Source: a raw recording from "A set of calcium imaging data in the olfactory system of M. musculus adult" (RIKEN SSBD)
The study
In vivo two-photon GCaMP imaging of sensory neuron cell bodies, their axon terminals in olfactory bulb glomeruli, and mitral/tufted cells, comparing activity during nasal airflow and during odors at several dilutions.

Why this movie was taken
It is one of many repeated trials in which the same fields are imaged at different nasal airflow rates. This is field anterior2, rate 50 (probably mL/min), trial 2; the record also lists rates 200 and 300 for this field. GCaMP (variant not recorded) in olfactory sensory neuron axon terminals brightens when calcium rises. Both panels show the same 509 x 509 µm field, 1.99 µm per pixel. Left: fluorescence, gray, fixed contrast, lightly smoothed. Right: dF/F against the mean of 0-9 s, blurred: black no change, red +12%, yellow +32%, white +60% or more, blue -10%, cyan -20%. There are 104 frames, 0.429 s apart (3-frame running mean), from 0.0 to 44.2 s. Airflow times are not recorded; onset near 13 s is only inferred from other trials in the series. No motion or bleaching correction; sniffs are not resolved, and fast flicker or banding may be aliasing.

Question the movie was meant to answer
Does calcium in the sensory axon terminals change during nasal airflow at this rate, and if so where and when?

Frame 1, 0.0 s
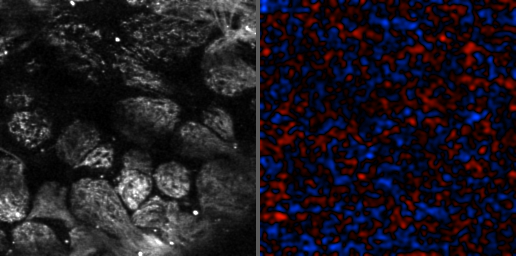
Olfactory sensory neurons send their axons from the nasal epithelium to the surface of the olfactory bulb. There, axons from neurons expressing the same odorant receptor converge on glomeruli and release glutamate onto mitral/tufted and periglomerular cells. GCaMP fills these axons, so this field shows fibre strands, probably in the nerve layer, running into about fifteen to twenty rounded glomeruli, many about 60-120 µm across. The unlabelled spaces between them probably hold juxtaglomerular cells and vessels.

When spikes reach the terminals, voltage-gated calcium channels open and GCaMP brightens, reporting presynaptic input before the bulb's output neurons process it. Other work shows that many of these neurons respond to mechanical pressure as well as odorants, through the same cAMP cascade in their cilia. Airflow could therefore activate some glomeruli without added odor, though traces of odor in the air could do so too. This trial tests a low flow rate.

For now the terminals appear to be at rest. The dF/F map shows only small rises and falls, smaller than a glomerulus and unrelated to glomerular borders, as expected from noise. The differences in resting brightness between glomeruli probably reflect axon density, GCaMP level or depth as much as resting calcium, so they do not indicate which are active.

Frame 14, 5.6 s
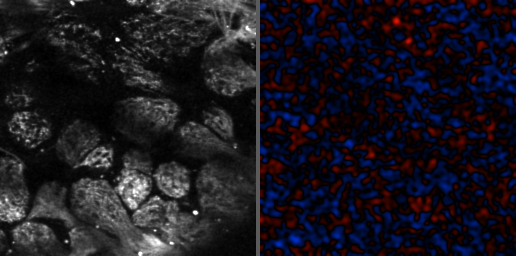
The sensory axon terminals stay at rest, with no glomerulus rising or falling as a unit through 5.6 s. Faint rises, such as one over part of a large central glomerulus near 1.7 s, fade within a second or so and are no larger than the surrounding flicker. Two tiny spots among the nerve-layer fibres recur between about 4 and 5.6 s, but they are far smaller than a glomerulus and lie where baseline signal is low, so they are not convincing axon activity.

Olfactory sensory neurons are known to fire spontaneously at low rates. Thousands of axons share each glomerulus, so unsynchronised spikes would probably average into a steady calcium level; a visible rise needs many of them to fire together. This interval is part of the 0-9 s reference, so steady activity, including any driven by the animal's own breathing, would not show as dF/F. The glomeruli also hold their position and shape, which makes this a usable baseline.

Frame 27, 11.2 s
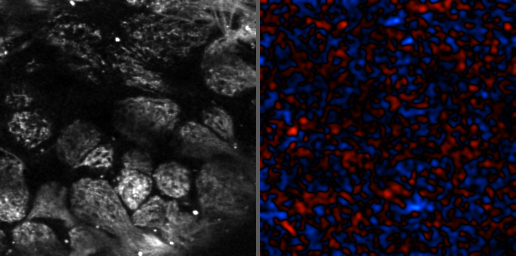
The sensory axon terminals still show no coordinated calcium rise, including in the first two seconds after the reference period ends. The glomeruli across the lower field dim slightly together near 6.4 s and brighten slightly near 7.3 s, then return to patchy flicker. Each glomerulus receives axons from its own receptor type, so a faint swing that ignores their borders fits noise, sniff-related aliasing or slight tissue movement better than receptor-specific input.

From about 8.6 to 11.2 s, a tiny spot inside the net-like glomerulus at one edge of the field stays raised, peaking near 10.3 s. It could be a few active axons, but the rest of that glomerulus does not follow. By 11.2 s, small rises and falls also lie at the margins of neighbouring glomeruli, so a slight shift of the bulb is more likely. The two nerve-layer spots noted earlier have been below baseline since about 7.3 s, which further weakens an axonal explanation.

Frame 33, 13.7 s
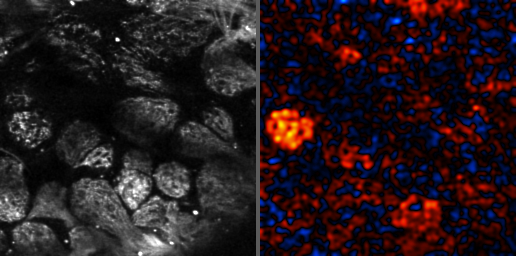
Sensory axons in a few glomeruli now take up calcium together, the first convincing input of the trial. Between 13.3 and 13.7 s the net-like glomerulus at the field edge rises across its whole width from baseline to about 16% (8-25% from place to place), and a lower central glomerulus rises more weakly, to about 7%. Both signals fill their glomerular outlines, with no matching dips to suggest movement. Three-frame averaging blurs the onset and may understate this first step.

Most neighbours, including brighter ones, stay near baseline, so the input is selective, as expected if only some receptor types are driven. The timing fits the inferred airflow onset near 13 s, and the edge and lower glomeruli begin to rise within the same frame in the other trials examined, so the input is tied to the trial rather than spontaneous. Pressure and trace odor remain indistinguishable. Weaker rises in the small net-like glomerulus near the centre, already patchily raised from about 12 s, and in the upper fibrous regions are still uncertain.

The earlier spot in the edge glomerulus had vanished by 11.6 s, so it was probably not the start of this response.

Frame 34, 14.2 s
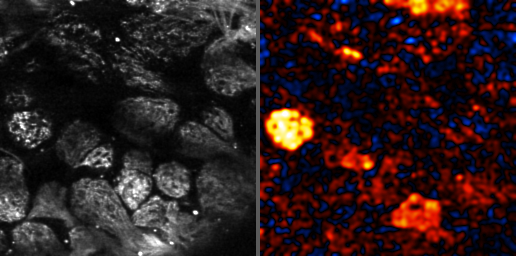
The driven glomeruli keep accumulating presynaptic calcium, so spikes are probably still arriving faster than the terminals can clear it. In 0.43 s the net-like edge glomerulus climbs from about 16% to 38% on average (22-53% across its width), and the lower central one doubles to about 14%. Frame averaging and GCaMP's own rise time smooth this climb, so the calcium entry itself may be faster.

The small net-like glomerulus near the centre now brightens too, unevenly and most at one end, as does a patch of fibrous tissue at the upper edge of the field. Both were uncertain before; because they grew alongside the clear responders, shared input is now likely. A short strand in the upper fibres also strengthens, possibly active axons.

Bright glomeruli touching the lower responder stay near baseline, so the input remains selective. Unequal amplitudes could reflect receptor sensitivity, the fraction of axons firing, or different resting fluorescence.

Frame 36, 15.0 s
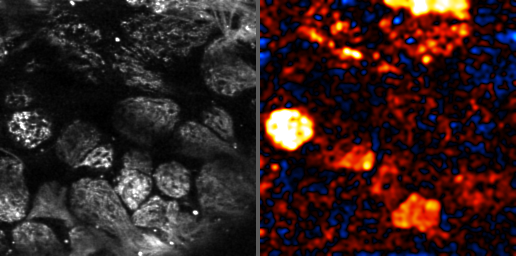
Calcium entry and clearance now come close to balance in the three responding glomeruli, while the upper-edge axons are still loading. The net-like edge glomerulus reaches about 50% on average by 14.6 s and gains almost nothing more by 15.0 s. Close to half its area is at the limit of the map, but its raw fluorescence, about twice baseline and hardly clipped, levels off too, so the plateau is real. The lower glomerulus likewise holds near 18%. The small central glomerulus fills in further, to about 18%, but remains strongest at one end; perhaps its active axons are unevenly distributed or part of it lies out of focus.

The upper fibrous tissue joins more clearly and later. The patch at the field edge climbs from about 19 to 44% and exceeds +60% in places, and the short strand and a cluster of spots below the patch strengthen at fixed positions across successive frames. That persistence favours active axons over flicker, though whether they are passing fibres or the top of a glomerulus is unclear.

Most other glomeruli remain near baseline, so the input is still selective.

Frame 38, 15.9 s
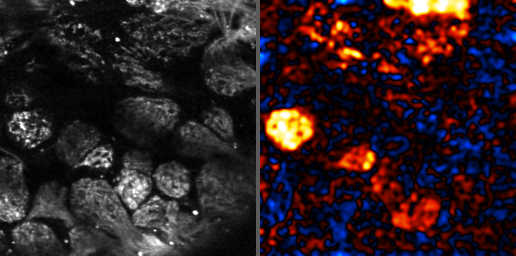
The balance in the driven terminals now tips from calcium entry to clearance, so the sensory input is probably weakening about two seconds after it began. The net-like edge glomerulus drops from about 50% to 39% on average, and the lower central one halves from 18% to about 9%. The lower one fades unevenly: a strip through its middle nears baseline while its two sides stay raised, perhaps two axon compartments or adjoining glomeruli.

Pumps and exchangers would remove the calcium, while ciliary adaptation, weaker stimulation or presynaptic inhibition by periglomerular cells could reduce entry; this movie cannot separate them. Many non-responding areas also dip slightly, so a field-wide dimming may add to the apparent fall, but only a little. A glomerulus at the lower edge begins to fall more than the rest, by about 4%.

The upper-edge patch peaks only at about 15.4 s, near 47%, and has barely declined by 15.9 s; the small central glomerulus holds near 16%. Their inputs, or their adaptation, are therefore probably slower. A weak, diffuse rise in the large glomerulus beside the lower responder mostly fades.

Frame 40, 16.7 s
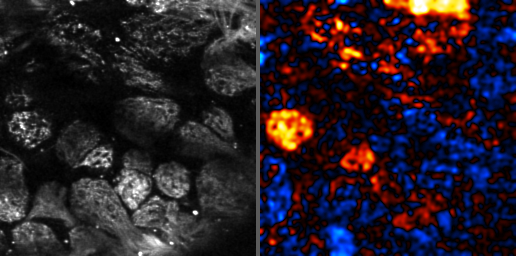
The driven terminals keep clearing calcium, but at different rates, so the inputs probably do not share one time course. The lower central glomerulus falls fastest: most of its signal goes by 16.3 s, leaving irregular patches that average about 3%. Its two sides no longer separate cleanly, which weakens the two-compartment idea. The net-like edge glomerulus reaches about half its peak and still holds about 12-35% across its width. The small central one falls to about 13%, mainly at its stronger end, becoming more even.

The upper-edge patch declines more slowly, from about 45 to 39%, and the short strand below it persists, so some axons there may still be firing.

The lower-edge glomerulus now falls sharply as a unit, from about -4% to -10% in under a second, while most neighbours dim by only 1-4%. It falls at this moment in all the other trials examined, so chance drift and bleaching are poor explanations. A stimulus-timed drop in tonic presynaptic calcium is more likely, perhaps through periglomerular GABA acting on GABA-B receptors, which restrain calcium channels in these terminals (PMC13223235), or through reduced firing in the nose. A focus or blood-absorption change repeated with each trial is not excluded.

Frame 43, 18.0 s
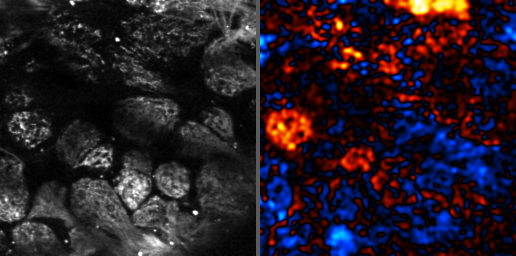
The sensory terminals continue to recover towards rest, with clearance outpacing calcium entry in the glomerular responders. The lower central glomerulus reaches baseline by about 17.6 s, leaving scattered changes that no longer follow its outline. The net-like edge glomerulus falls gradually to about 14% (7-23%), still raised across nearly its whole width, and the small central one to about 9%. This slow tail could reflect residual firing, slow calcium extrusion or slow GCaMP unbinding. In the trials at faster airflow the edge glomerulus is still near its peak at this time, so this early decay is a feature of the low flow rate, probably because the weaker drive adapts.

The upper-edge patch also declines, from about 39 to 32%, but far more slowly, and the strand and spots below it persist. Sustained signal beside decaying ones suggests some axons are still being driven. The same slow course appears in the other trials at this rate, which makes chance tissue drift an unlikely cause.

The dimming in non-responding tissue is now steady, strongest in the lower-edge glomerulus at about 11%. Because it recurs there from trial to trial, reduced tonic input or presynaptic inhibition is favoured, though a repeated optical change remains possible.

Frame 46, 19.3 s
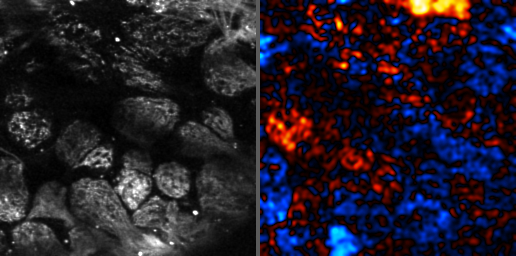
The glomerular responders are almost back to rest, so most of the sensory input to them has probably ended and clearance is finishing. The net-like edge glomerulus falls to about 10% (3-18%) and is no longer evenly raised, while the small central one breaks into patches averaging about 6%, barely above its surroundings. The lower central glomerulus now drops about 4% below its starting level, slightly more than neighbouring glomeruli, so its resting calcium may have fallen beneath baseline after its response.

The fibres below the upper-edge patch weaken, with the spot cluster shrinking and the strand falling from about 16 to 6%, but the patch itself is levelling off near 29%. If the fibres and patch shared one input, they should decline together, so the patch's axons are probably still driven.

The dimming deepens to about 14% in the lower-edge glomerulus and becomes more coherent in the large one near the upper fibres, at about 3%. The lower-edge fall is far larger than the shared dimming of the field and repeats in other trials, which again favours reduced presynaptic calcium there; the small, widespread part could be optical.

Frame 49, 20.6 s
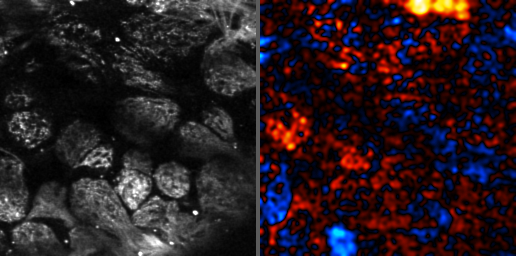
The driven terminals nearly stop falling, but this is probably not renewed sensory input. The net-like edge glomerulus eases from about 10 to 8%, and the small central one firms up by about 2%. Over the same second, much of the tissue across the lower field, including the lower central responder, brightens by 2-4%, moving from slightly below baseline to at or just above it. Because that lift crosses glomerular borders, and is absent at this time in the other trials examined, it fits a shared change in focus, blood absorption or slow sniff-related aliasing better than receptor-specific firing, and it could be masking further calcium clearance.

The partial reversal of the dimming, including in the large glomerulus beside the upper fibres, argues against bleaching as its main cause, since bleached GCaMP would not recover this way. The lower-edge glomerulus stays about 12% down despite the lift, so its fall has a separate, local cause, probably reduced presynaptic calcium. The large one at the field edge below the net-like responder also stays dim, by about 4%, but that edge of the tissue has shifted sideways by up to about a micrometre, so displacement could explain it.

The upper-edge patch holds near 29% while the fibres below it remain weak and patchy, which favours sustained firing in the patch's axons.

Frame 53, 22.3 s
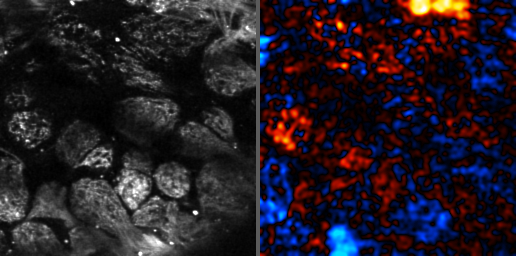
The two remaining glomerular responders keep a low calcium plateau, so their terminals probably still balance a little entry against clearance, or extrude the last calcium very slowly. The net-like edge glomerulus stays near 8% in patches, and the small central one near 6-8%. The lift shared with non-responding tissue is meanwhile receding, so it does not explain why the edge glomerulus holds. No new glomerulus brightens as a unit.

The lower central responder, just below the round bright glomerulus, now dims across much of its width to about 4% below its starting level, while its immediate neighbours sit at or above theirs. A glomerulus that took up calcium at 13.7 s has therefore undershot its baseline. A similar undershoot follows in the other trials at this rate, so tissue displacement is an unlikely cause. Lower spontaneous firing after adaptation, or presynaptic inhibition recruited by its own earlier activity, could lower tonic calcium.

The lower-edge glomerulus deepens to about 16% below baseline, and the large one beside the upper fibres dips by about 2%. The upper-edge patch stays on a plateau near 30%, so its axons are probably still driven.

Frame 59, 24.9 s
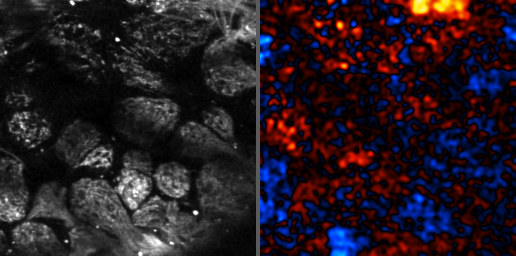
Two long-lasting changes now begin to reverse together: the upper-edge axons lose calcium and the dimmed lower-edge glomerulus recovers. The patch falls from about 30 to 24%, most of it after 23.6 s, and the lower-edge glomerulus rises from about -16 to -10% over the same second or so. In the trials at faster airflow the edge glomerulus, which stays active through the stimulus, falls at about 23-25 s. Airflow therefore probably stops near 24 s here too, and both changes would mark the end of the stimulus: excitation of one group of axons and suppression of another are released together. Such a timed recovery rules out simple bleaching and makes chance drift unlikely.

The early responders hardly take part. The net-like edge glomerulus slips only from about 8 to 6% and fragments along its outer parts, while the small central one holds near 5-7%. Both were close to rest before the probable end of airflow, so their input had already adapted. The lower central glomerulus stays about 4% below its starting level.

No new glomerulus is recruited. The large edge glomerulus below the net-like one stays dim, while the faint wedge-shaped glomerulus beside it is weakly raised; a slight sideways shift of that edge of the tissue could produce both.

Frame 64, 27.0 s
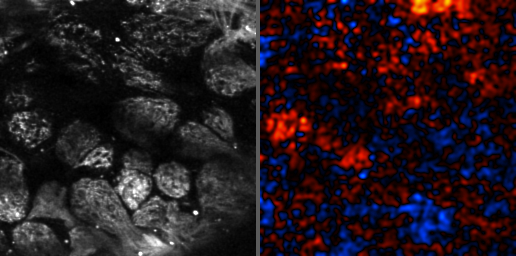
The upper-edge axons and the lower-edge glomerulus keep returning towards rest, as expected if the stimulus has ended. The upper-edge patch falls from about 24 to 13% in two seconds, so its axons have lost much of their drive and are clearing calcium. Over the same time the lower-edge glomerulus climbs from about -10 to -3%. The large edge glomerulus below the net-like one also loses most of its dimming.

The large glomerulus beside the upper fibres, slightly below baseline at 24.9 s, drifts up to about 3% above it by 27.0 s, first on one side. This could be recovery from mild suppression or the start of a new input; it is still too small to tell.

The two early responders barely change. The net-like edge glomerulus stays near 6-7% and the small central one near 7%, so the apparent knitting together of their signal is within the flicker and is not convincing renewed input. The lower central glomerulus stays about 4% below its starting level, so its undershoot outlasts the recovery of the lower-edge glomerulus and probably has a different cause.

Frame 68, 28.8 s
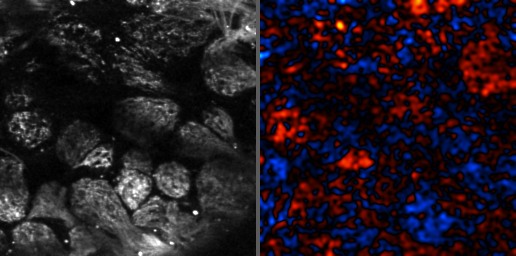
A new glomerulus is joining: sensory axons in the large one beside the upper fibres gain calcium together. Its signal begins as a patch on one side near 27 s, spreads over successive frames, and by 28.8 s covers most of its outline at about 5% on average (1-8%). Growth up to the glomerular border favours shared input over noise. A slow focus shift is unlikely, because the same glomerulus starts to rise at 28-29 s in all three other trials at this rate. The rise follows the probable end of airflow by several seconds and does not appear in the two faster-airflow trials examined, so it is unlikely to be direct pressure on the cilia. Lingering trace odor that faster air would flush away, or a change in breathing after the airflow, could explain it.

The earlier responders do not clearly rise with it. The net-like edge glomerulus stays near 5-6% with gaps, and the small central one near 7-8%. The lower central glomerulus is still about 3% below its starting level. The upper-edge patch falls to about 7%, and the lower-edge glomerulus is nearly back to baseline, so the changes that lasted through the airflow have largely ended.

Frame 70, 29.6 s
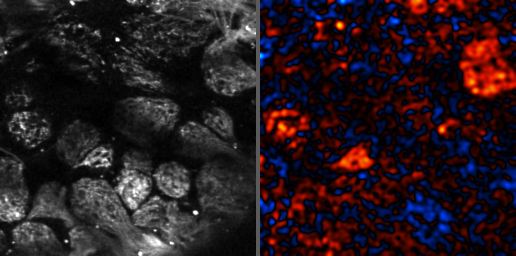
Sensory axons in the large glomerulus beside the upper fibres are now clearly gaining calcium together, so a late input has recruited a glomerulus that the first wave left out. Its signal doubles from about 5 to 10% (5-16%) in 0.85 s, fills the outline and stops sharply at the border, while adjoining tissue does not follow.

The small central glomerulus rises too, from about 8 to 13%, so it may share part of this late drive; the net-like edge one stays near 5-6% and does not. A change in breathing or late trace odor could drive the two risers, with receptor sensitivity setting who leads.

A spot at the tip of a nearby elongated glomerulus brightens by about 10% over two frames and extends along its margin. It could be a few active axons or a slight edge shift. The lower central glomerulus still sits about 3% below its starting level. The lower-edge glomerulus has crossed to about 3% above its own, so its suppression is over.

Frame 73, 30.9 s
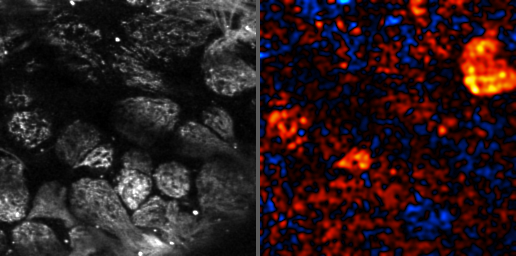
The late-recruited sensory axons keep accumulating calcium, so spikes are probably still arriving at the large glomerulus beside the upper fibres faster than its terminals can clear the calcium. Its signal climbs steadily from about 10 to 18% (10-29%), most along its lower margin. Some regions lag, perhaps because fewer active axons lie there or overlying nerve-layer fibres dilute the signal. This build-up has lasted nearly 4 s, whereas the edge glomerulus reached its peak within about 1.5 s. That suggests gradually strengthening input, such as slowly arriving trace odor, rather than an abrupt airflow step.

The earlier responders do not keep pace. The small central glomerulus peaks near 16% at 30.5 s and stops gaining, while the net-like edge one gains only about 2%, to 8% in patches, alongside a similar lift in nearby non-responding tissue.

The rise in the elongated glomerulus spreads faintly along its outline by 30.0 s but fades by 30.9 s, so recruitment there is unconvincing. The lower central glomerulus remains about 5% below its neighbours, so its undershoot persists under the shared lift.

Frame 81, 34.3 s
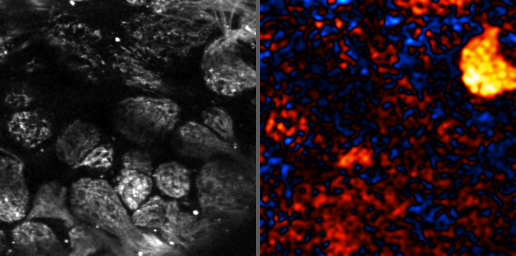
The late-recruited axons enter a second phase of calcium build-up, so their input probably strengthened again after a brief pause. The large glomerulus beside the upper fibres stalls near 20% from about 31.3 to 32.6 s, then climbs to about 30% (20-44%) by 34.3 s and is now visibly brighter in the raw fluorescence, about 1.5 times baseline. The pause could be a short balance between entry and clearance, or a drop in drive with one or more breaths. The lagging parts fill in too, so their axons were slower or weaker rather than silent.

The earlier responders do not follow. The net-like edge glomerulus thins to about 4%, a ring with a hollow middle, and the small central one settles near 11%, mainly in its upper half. Small dips beside both fit a slight sideways displacement, which contributes to such weak remnants. A common drive for all three is therefore unlikely.

A faint rise of a few percent in the lower field crosses glomerular borders, so most of it is probably optical; it also lifts the lower central glomerulus back to its starting level, although that glomerulus stays below its neighbours. The lower-edge glomerulus rises more than the field, to about 7% above its original baseline, possibly a rebound after its earlier suppression.

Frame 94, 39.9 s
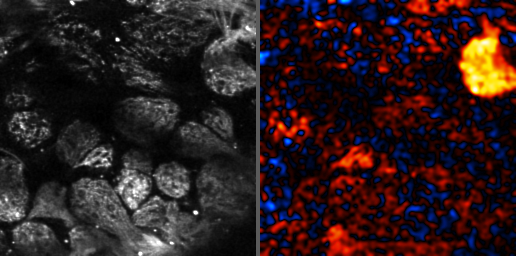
The late-recruited axons stop gaining calcium and hold a plateau, so entry and clearance are probably in near balance. The large glomerulus beside the upper fibres peaks near 34% at about 36 s and is still near 30% (19-41%) at 39.9 s, losing some of its brightest spots and weakening along its inner margin. Because the lower central responder lost most of its signal within about 2 s, passive clearance alone is unlikely to sustain this; the axons are probably still firing. A tapered extension toward the nerve-layer fibres stays raised too, perhaps the axon bundle feeding this glomerulus.

The small central glomerulus holds near 10-13%, dipping to about 7% around 38.2 s and then recovering, while the edge glomerulus remains in fragments near 5%.

The lower-edge glomerulus that dimmed earlier now stays about 8-10% above its original baseline, more than the field around it. It overshoots in other trials at this rate too, though in some by only a few percent, so a rebound in tonic input after the suppression is possible. The lower central glomerulus stays about 3-4% below its neighbours; its apparent dips and recovery mostly follow brightness changes shared by the lower field, so the lasting undershoot, not these swings, is the biological signal.

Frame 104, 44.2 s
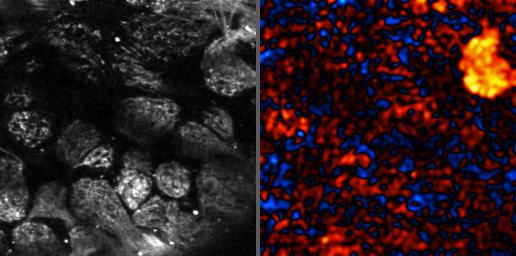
The late-recruited axons begin to lose calcium slowly, so their drive is probably easing rather than stopping. The large glomerulus beside the upper fibres slips from about 30 to 24% (14-33%), mostly by 42.5 s, weakening along its inner margin. The movie ends before it recovers, so the input's full duration is unknown.

The small central glomerulus also declines, from about 12 to 6%. The net-like edge glomerulus keeps only fragments near 5%, with a fixed dip beside its raised spots, so slight tissue displacement probably explains part of its remaining signal. The lower-edge glomerulus remains about 7% above its original baseline to the end, so its rebound has not clearly ended.

Overall, presynaptic calcium rose in only a few glomeruli, in a brief early wave near the inferred airflow onset and a slow late one, while one glomerulus was suppressed for about ten seconds and an early responder undershot its baseline. Other trials at this rate repeat this sequence, so it is tied to the trial, and the late wave probably follows the end of airflow. Without recorded airflow times or a no-flow control, the excitation still cannot be assigned to pressure rather than trace odor.

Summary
Olfactory sensory neurons sharing a receptor send their axons to common glomeruli, where spikes open calcium channels and trigger transmitter release. GCaMP reports this presynaptic calcium before output neurons process it. The terminals showed no coordinated rise until about 13.3 s. By 13.7 s, calcium was rising together in a net-like edge glomerulus and a lower central glomerulus, joined by a small central one and an upper-edge fibrous patch. The edge glomerulus peaked near +50% on average at 14.6-15.0 s, while most neighbours stayed near baseline, so the input was selective. Clearance then overtook entry: the lower glomerulus was back at baseline by 17.6 s and then stayed about 4% below it, whereas the edge and small central ones kept weak remnants. A lower-edge glomerulus fell by up to 16% between about 15.5 and 24 s. The upper-edge patch held near 30% until about 24 s; it and the lower-edge glomerulus then returned towards rest together, probably as airflow stopped. From about 27 s, axons in a large glomerulus beside the upper fibres gained calcium slowly, peaked near 34% at 36 s, and were still near 24% at 44.2 s, probably through continued firing.

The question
This movie answers the question largely. Calcium in the sensory terminals clearly changes during the trial, in a few glomeruli. The 15.0 s frame shows the early wave, which starts by 13.7 s and is mostly gone from the glomeruli by 20.6 s. The 22.3 s frame shows the suppressed lower-edge glomerulus and the undershooting lower responder; the 28.8 and 44.2 s frames show the late glomerulus joining and staying raised. The main sequence recurs in the three other trials at this rate. Airflow times were not recorded, but in trials at the two faster rates the edge glomerulus stays active until about 23-25 s, so airflow probably runs from about 13 to 24 s and the late rise comes after it. In other work, about half of glomeruli respond to airflow (PMC13116878), but this movie cannot separate pressure from trace odor or breathing. Small residual signals in the edge glomerulus may partly be displacement.

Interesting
1. Late, slow recruitment. The large upper glomerulus ignored the early wave, then rose for about 9 s. It does so in all four trials at this rate but not in the two faster-airflow trials examined, so it is tied to the low-flow trials, not chance drift. Its axons may detect lingering odor that faster air flushes away, or a change in breathing. I am confident of the rise, not its cause. Recorded respiration, filtered air and no-flow controls would test this.

2. Unequal adaptation. At this rate the edge and lower glomeruli decay within a few seconds, probably while airflow continues, whereas the upper-edge patch holds. At faster flow the edge and lower glomeruli respond for longer. Receptor-specific adaptation or different inhibition could explain this. Confidence is moderate. Matching peak amplitudes across flow rates, with GABA-B block, would test it.

3. Suppression and undershoot. The lower-edge glomerulus dims in every trial examined and recovers after about 24 s, and the lower responder undershoots after its response. Presynaptic inhibition through GABA-B receptors, known to act on these terminals (PMC13223235), or reduced tonic firing could lower calcium. Confidence is moderate, because a focus or blood-absorption change repeated with each stimulus could also contribute. A calcium-insensitive reference label, motion correction and GABA-B block would separate these.

